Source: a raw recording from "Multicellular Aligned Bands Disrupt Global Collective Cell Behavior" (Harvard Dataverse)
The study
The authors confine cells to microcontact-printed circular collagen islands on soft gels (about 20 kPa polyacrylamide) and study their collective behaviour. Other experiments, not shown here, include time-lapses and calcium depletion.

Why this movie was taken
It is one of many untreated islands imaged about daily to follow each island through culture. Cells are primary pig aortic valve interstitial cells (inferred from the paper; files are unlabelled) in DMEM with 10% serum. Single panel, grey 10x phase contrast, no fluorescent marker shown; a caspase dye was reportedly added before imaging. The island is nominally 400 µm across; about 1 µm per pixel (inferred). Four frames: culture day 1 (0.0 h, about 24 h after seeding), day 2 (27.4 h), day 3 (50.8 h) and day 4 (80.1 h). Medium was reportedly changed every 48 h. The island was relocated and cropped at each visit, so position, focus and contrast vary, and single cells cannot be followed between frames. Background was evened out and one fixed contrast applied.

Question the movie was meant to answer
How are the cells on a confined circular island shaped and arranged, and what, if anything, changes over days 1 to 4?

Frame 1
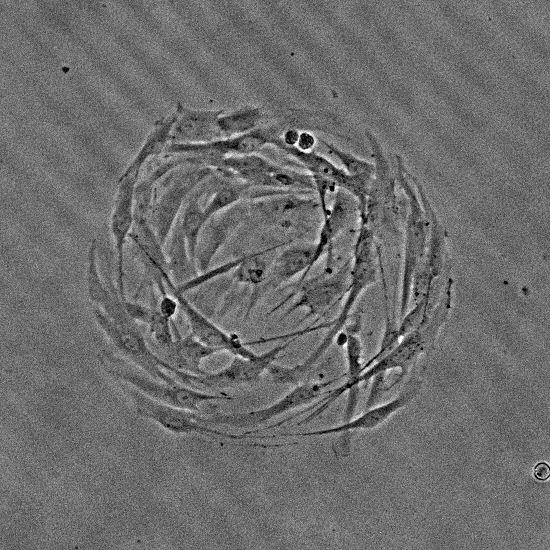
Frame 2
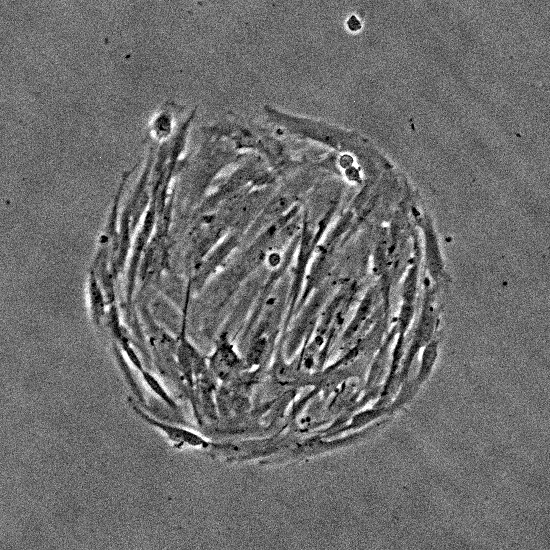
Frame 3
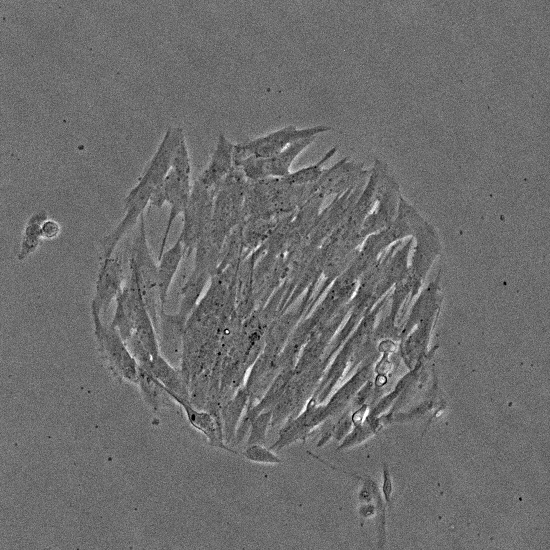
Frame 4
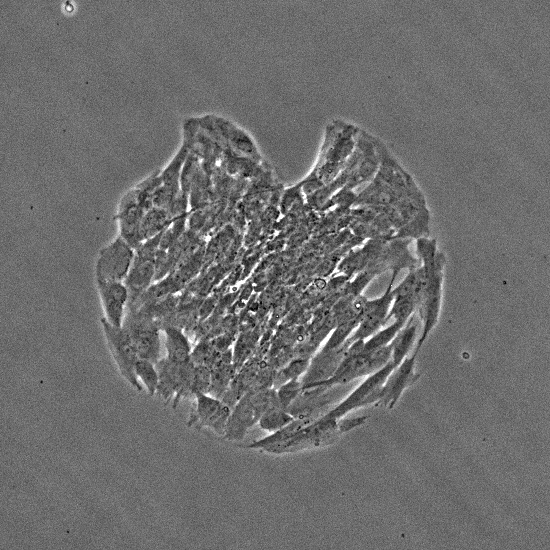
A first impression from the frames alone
Circular order at day 1 gives way to one axis, as if a central whorl split into two orientation defects that moved to the rim. At 0 h the rim cells and upper interior ridges form arcs around an off-centre, pale, weakly ordered interior. At 27 h a straight axis fills the middle while the rim still follows the edge, so orientations clash at both ends of the axis. At 53 h edge-following is lost at those ends, and at 80 h the bay lies near the upper one. In other work, confined elongated cells behave like a nematic: tangential order forces a total charge of +1, usually carried by two +1/2 defects, which disappear if rim anchoring is lost. Defects in other cell layers are sites of concentrated stress, cell loss or piling up. The notes describe the clash but do not treat it as defects. A defect as the origin of the breach is inference; no defect was tracked, and the 0 h interior is too sparse for a clean field.

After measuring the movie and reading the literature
Two alignment flaws precede tearing of cell islands
On four round islands of heart-valve cells, each had two points where cell alignments clash by the second day, near the ends of a band of aligned cells, and the sheet later opened near one end, but whether these points cause the opening is untested.

Valve interstitial cells are long and thin, and crowded on a disc they lie along its edge. Such a layer cannot be aligned everywhere; it must contain orientation defects adding up to +1. The first reader proposed that a central whorl splits into two half-charge defects that move to the rim, where the sheet later opens.

Three things must be said first. No cause was tested: there are no force data and only one frame a day. The split was not seen in any of four islands. And the test that guards against a shared direction, swapping breaches between islands, gives the true pairing only second place of 24 (p about 0.08).

The change in pattern is real. Inner alignment rises from 0.56 to 0.87 and 0.96, while edge-following in the outer band is 0.86, 0.87 and then 0.49. Two +1/2 defects appear in 15 of 15 settings on day 1, at 0.44 and 0.46 of the radius, and on day 2, at 0.67 and 0.77. They survive shifts of the hand-set circle. Synthetic discs show that a single whorl would have been recognised, so the pair was already separate at the first image.

All four islands show two defects on day 2 and later open near one axis end. Three of four have a stable, separate pair on day 1; island 23 is undecided. The radii are near the 0.669 known for spindle-shaped cells in a disc. One defect moved inward (0.65 to 0.51), so outward movement is a trend.

Breaches lie on average 10.8 degrees from the nearest day 2 defect, against 45.8 by chance (p=0.002 if the four islands are independent). But axis ends do almost as well (15.0), three of four breaches point to the image top, and the main island's breach is nearer to an earlier edge notch (7 degrees) than to its own defect (27). A contractile band pulling on its ends, or for this island an old gap in the rim, explains the breach without the defects.

Day 2 edge-following is weaker at the pole that later opens in four of four islands, by small margins and chosen after the fact; one island reverses on day 3. The breach-side defect seemed to leave first, but in two of three islands a search closer to the edge often finds it there.

One plane and one cropped frame a day could not create this pattern, but they hide the order of events. The source paper is about aligned bands and could not be opened. I judge this a sound new example, in valve cells, of known confined-nematic order, with a suggestive but unproven link to where the sheet opens.

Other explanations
1. Contractile aligned band pulling on its ends; the defect is a geometric by-product. For: axis ends 15.0 v defects 10.8 degrees, not separable with n=4; I recall, unopened, that the source abstract describes raised traction and detachment at band ends. Against: nothing measured here; no force data. About 0.55.

2. Pre-existing gap in rim cells or printed collagen. For: in the main island day 1 and day 2 edge notches lie 9 and 7 degrees from the breach; in island 23 rim order was already weak at the breach pole on day 1 (0.41 v 0.91). Against: in the other three islands day 1 notches are 47, 19 and 110 degrees away and day 2 notches 143, 148 and 37 (day 1 p=0.047, day 2 p=0.41, n=4). About 0.15 overall, higher for this island.

3. Shared direction (medium change, stamp or gel gradient). For: three of four breaches point to the image top (-84, -98, -95), and the swap test gives only p about 0.08. Against: island 23 has a different axis and a breach to match (165, -176). About 0.2.

4. Artefact. Debris shows 19-1 and 23 were not rotated between visits; rotation of 20-2 and 7-1 is untested, though their axes are stable between days 2 and 4. One plane and one frame per day, cropped by the authors, cannot make a +1 to bipolar pattern, but can hide overlapping cells and the order of events. About 0.03 for the main pattern; higher for anything within 5% of the edge.

5. Single central whorl that later splits: not supported on day 1 in 3 of 4; may precede imaging; island 23 undecided.

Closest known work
Nearest opened: PMC8767198 (passages), which reviews Duclos et al. 2017 (original not opened): spindle-shaped cells in a disc have only two +1/2 defects, at 5^-1/4 = 0.669R. Same pair, similar radii. Left as new: valve cells, and the loss of edge-following and later breach near a pole, which the passages read do not mention.

PMC13469578 (opened passages): model, citing MDCK on soft substrates, in which defects localise stress and start holes. Differs: epithelia, holes rather than edge breach.

PMC5789434 (opened passages): theory; confined charge splits into 1/2 defects near the boundary with a near-uniform centre. No cells.

PMC13594122 (opened passages): myoblast nematic; cites monolayer rupture among defect roles. Different process.

PMC10112887 (abstract only): model linking extrusion to nematic defects.

PMC10334361 (source, not openable): same islands and bands; probably band-end detachment (recollection).

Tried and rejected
- Automatic circle fitting: pulled off by debris; circles set by hand, then jittered.
- First permutation test redrew the angle for each defect (null 60); replaced (corrected).
- Swap test between islands: true pairing 2nd of 24 for both defects and axis ends; weakens the p=0.002.
- Edge notch as predictor: good in the main island only; day 2 p=0.41.
- Day 3 rim order as pole predictor: fails in 7-1.
- 'Defect gone' at the breach side: becomes 'near the edge' in 19-1 and 7-1.
- Day 4 defect counts: unstable.
- Sibling island 20-1, wanted to test rotation: not in the list.

